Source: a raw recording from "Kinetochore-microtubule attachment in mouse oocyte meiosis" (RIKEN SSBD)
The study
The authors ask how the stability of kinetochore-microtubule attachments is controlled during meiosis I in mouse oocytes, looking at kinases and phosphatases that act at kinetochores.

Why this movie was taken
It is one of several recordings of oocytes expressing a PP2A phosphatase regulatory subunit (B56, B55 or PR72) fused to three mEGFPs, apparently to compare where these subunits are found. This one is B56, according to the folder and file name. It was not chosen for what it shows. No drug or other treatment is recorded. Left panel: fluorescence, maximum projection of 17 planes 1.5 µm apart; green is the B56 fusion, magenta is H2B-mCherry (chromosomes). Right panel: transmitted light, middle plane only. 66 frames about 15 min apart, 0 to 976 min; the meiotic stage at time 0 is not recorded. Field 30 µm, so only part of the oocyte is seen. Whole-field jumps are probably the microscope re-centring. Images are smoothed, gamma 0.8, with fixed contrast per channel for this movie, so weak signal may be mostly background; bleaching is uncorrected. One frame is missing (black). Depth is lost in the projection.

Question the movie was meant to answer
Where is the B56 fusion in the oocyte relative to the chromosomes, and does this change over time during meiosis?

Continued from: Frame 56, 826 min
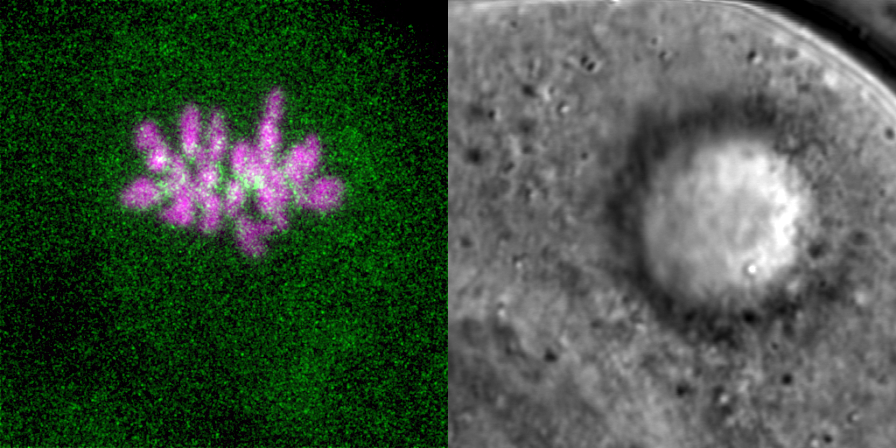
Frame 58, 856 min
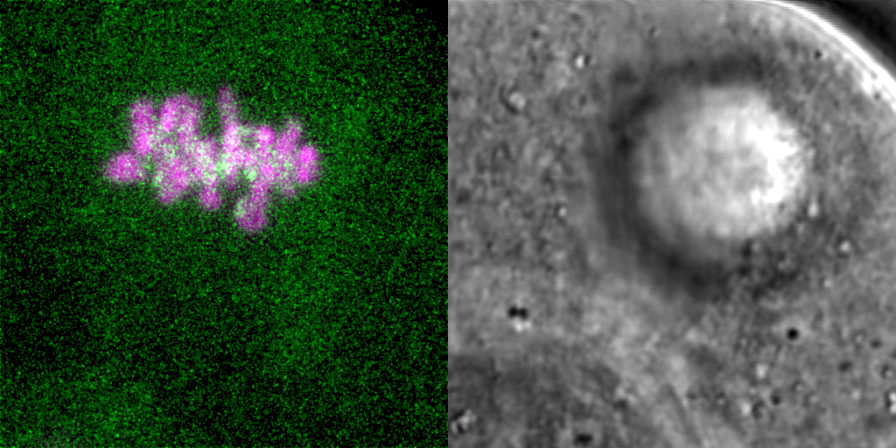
The oocyte still holds its sister chromatids together, now about 90 minutes after two rows first appeared. That makes ongoing anaphase II unlikely and fits a metaphase II-like hold, probably maintained by Emi2, though neither Emi2 nor cohesin is visible here. H2B-mCherry shows the fan of arms partly closing. The group shortens along the spindle axis from about 11.5 to 9.5 µm while staying 14 to 15 µm wide, and by 856 minutes the longest arm is shorter and neighbouring dyads overlap more. Microtubules probably keep shifting the free arms, although a small spindle turn could foreshorten them. One dyad still juts out on one side throughout, so the plate remains loose.

B56 stays concentrated along the plate's middle at both 841 and 856, falling away toward the arm tips in much the same way each time. Individual foci shift among the dyads, as expected if the centromeres are unevenly aligned or the plate tilts slightly, without B56 spreading onto arms. B56 over the plate again stands further above the cytoplasm than at 751, under similar illumination, so it is probably still accumulating.

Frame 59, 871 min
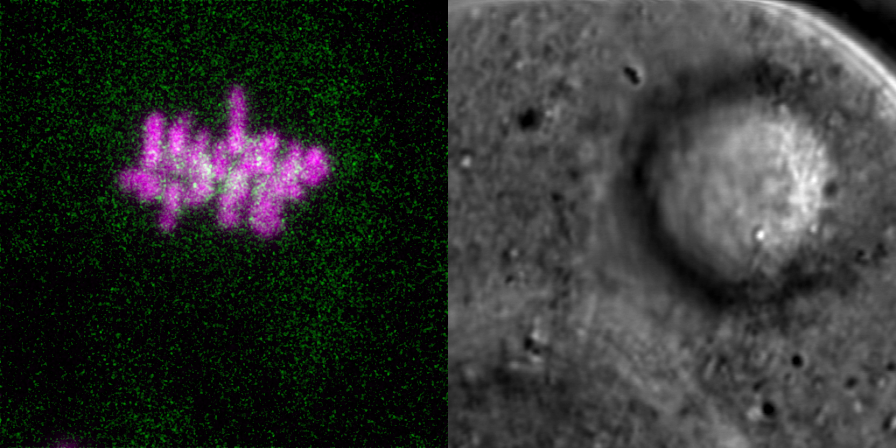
The oocyte still holds its sister chromatids together in meiosis II, with a more orderly plate and no poleward separation, in keeping with a metaphase II-like hold. H2B-mCherry resolves more dyads side by side, with arms projecting from both sides of a shared middle. The plate stays about 14 µm wide and its main body about 8 to 9 µm along the spindle axis. The dyad that jutted out at 856 minutes now lies among similar arms, while one slender arm stands out more clearly on the other side. Microtubules may be realigning the arms, although a slight spindle turn could also make them clearer.

B56 lies mostly within the middle, leaving the long arm and most outer tips nearly bare. The diffuse signal falls by more than half along with the transmitted light, yet B56 over the plate loses only about a tenth of its excess above the cytoplasm, so it remains firmly associated with the dyads.

A small H2B-mCherry patch at the field edge, about 20 µm from the plate and faintly visible since 856, may be polar-body chromatin. That fits the bright dome being a droplet rather than the polar body.

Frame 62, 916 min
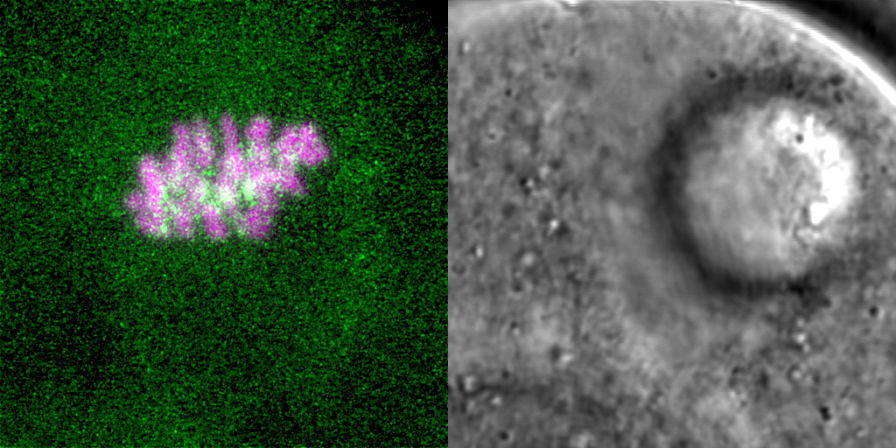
The oocyte keeps its sister chromatids together in a metaphase II-like hold, now about 150 minutes after the two rows first appeared, with its free arms still shifting around a stable middle. H2B-mCherry shows the long slender arm shorter at 886 minutes, prominent again at 901 and drawn in at 916, so it swings or tilts rather than steadily retracting. With it drawn in, the plate spans about 8 µm along the spindle axis and stays 13 to 14 µm wide. Microtubules probably keep moving the arms while centromeres stay held near the equator.

B56 puncta form a line through the middle at 886, spread along it at 901, and gather into bright clusters between dyads by 916, with a few toward one end of the plate. Most outer tips stay nearly bare, supporting persistent centromere or kinetochore binding. Illumination and the diffuse signal rise at 916, but B56 over the plate also stands about a quarter further above the cytoplasm than at 856, when both were similar. The dyads are probably still gaining B56.

The small H2B-mCherry patch at the field edge fades at 886 and is gone by 901, leaving its polar-body identity unconfirmed.

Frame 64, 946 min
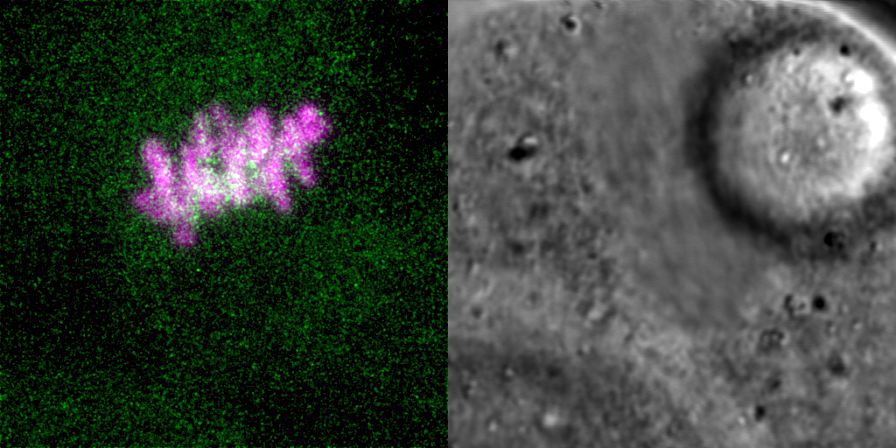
The oocyte keeps its sister chromatids together in a metaphase II-like hold, now about 180 minutes after two rows first appeared, while its free arms keep shifting. H2B-mCherry shows one arm projecting from one side of the plate at 931 minutes and drawn in by 946, when a short arm juts from the opposite side at the plate's end. The plate stays about 13 µm wide, so these look like arm movements or small tilts, without poleward segregation.

The organelle-poor zone stands out more clearly by 946, running some 20 µm roughly across the plate with faint streaks. This supports a spindle lying nearly flat, with its axis perpendicular to the plate.

B56 puncta form a line through the middle at 931 and a blurrier central cluster by 946, while most outer tips stay dim. The diffuse signal falls by about a third between these frames, yet B56 over the plate stays as far above the cytoplasm. At 901, with matching illumination and diffuse signal, that difference was about a fifth smaller. The probable centromeres or kinetochores therefore seem to keep or gain B56 rather than follow the cytoplasmic signal.

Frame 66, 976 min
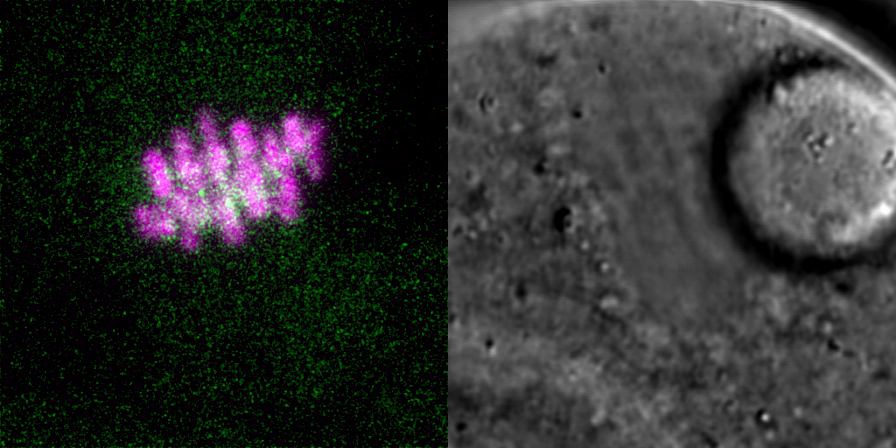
The oocyte ends the recording in the same metaphase II-like hold, about 210 minutes after two rows first appeared, with its plate more ordered. By 961 minutes H2B-mCherry resolves short, plump arms side by side on both flanks of a shared middle, and this persists at 976. The plate stays about 13 µm wide and 8 to 9 µm along the spindle axis, so the two rows are probably splayed sister arms rather than separating chromatids. The arm jutting from one end at 946 now lies among its neighbours. Curved streaks, clearer by 976, run alongside the arms through the organelle-poor zone, further supporting a nearly flat spindle.

B56 stays within the middle and between dyads while most outer tips remain dim, despite dimmer diffuse B56 signal at 976. Across the movie, foci appear at probable kinetochores from mid-prometaphase I, are lost by anaphase I and return in meiosis II. Between 541 and 961 minutes, at similar illumination, B56 over the chromosomes rises roughly tenfold relative to the nearby cytoplasm, whose own signal changes by about a third or less. Whether it protects cohesin or stabilises attachments here is not tested.

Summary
The oocyte completes meiosis I and reaches a metaphase II-like hold. It starts in prophase I; its nucleus breaks down within 15 minutes, probably as CDK1 rises. H2B-mCherry shows bivalents condensing into a loose ring by 60 minutes, as if microtubules push them over a spindle ball. A bipolar spindle then stretches them along its axis from about 180 minutes, and they gather near the equator by 360. Homologues separate between 390 and 405 minutes, and a probable polar body bulges by 420. At 496 and 511 minutes a second chromatin group comes into view, and the view probably switches from the polar-body set to the oocyte's dyads, clear by 526. These gather into a plate, show two rows of arms from 766, and stay unseparated to 976.

In other work, Aurora kinases release faulty attachments, PP2A-B56 opposes them, the APC/C triggers homologue separation, and Emi2 holds metaphase II [PMC7072534, PMC11811201]. None of these activities was measured here.

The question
The movie answers much of this. Most B56 is diffuse in the cytoplasm. At 0 minutes it is reduced over the nucleolus and parts of the nucleus, then fills the nuclear space by 15. No convincing foci appear in early prometaphase I. Faint puncta mark probable kinetochores at bivalent ends from 165 minutes and multiply to 330 to 360. They are lost by 405, which dimming alone does not explain, because foci were clear at 360 over an even weaker diffuse signal. Foci return at 601 to 616. B56 over the dyads then rises steadily, roughly tenfold above nearby cytoplasm between 541 and 961 minutes at similar illumination, while the cytoplasmic signal changes by about a third or less. It concentrates along the plate's middle and fades toward the arm tips. Another B56 oocyte shows a similar rise and a B55 oocyte does not, so H2B-mCherry bleed-through is unlikely. No centromere or kinetochore marker confirms the site, and swings in the diffuse signal mostly follow illumination.

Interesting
1. Bound B56 disappears at anaphase I and builds up for about seven hours in meiosis II. Sgo2 likewise leaves pericentromeres as meiosis I ends and returns as oocytes progress into metaphase II [PMC12436617], so it may be the recruiter; I am confident of the rise, not of its cause. Measuring B56 with Sgo2 and BubR1 markers, after depleting each, would test it.

2. Sister arms probably splay for about 210 minutes (766 to 976) while B56 stays in the middle. Centromeric cohesin may hold the dyads, but this need not mean that B56 protects it: pericentromeric cohesin was found largely unprotected in metaphase II arrest [PMC12436617]. I am fairly confident that sisters do not segregate, less so of the geometry. Imaging Rec8 and centromeres would help.

3. B56 foci appear around 165 minutes, just before bivalents stretch, and homologues later separate with no tight plate seen. Recruitment may follow kinetochore maturation or tension, and nocodazole would separate these. The checkpoint responds weakly to a few misaligned chromosomes in mouse oocytes [PMC3898714], but spindle tilt could hide a plate at 390. Confidence is low; faster three-dimensional imaging with Mad2 and securin reporters would help.

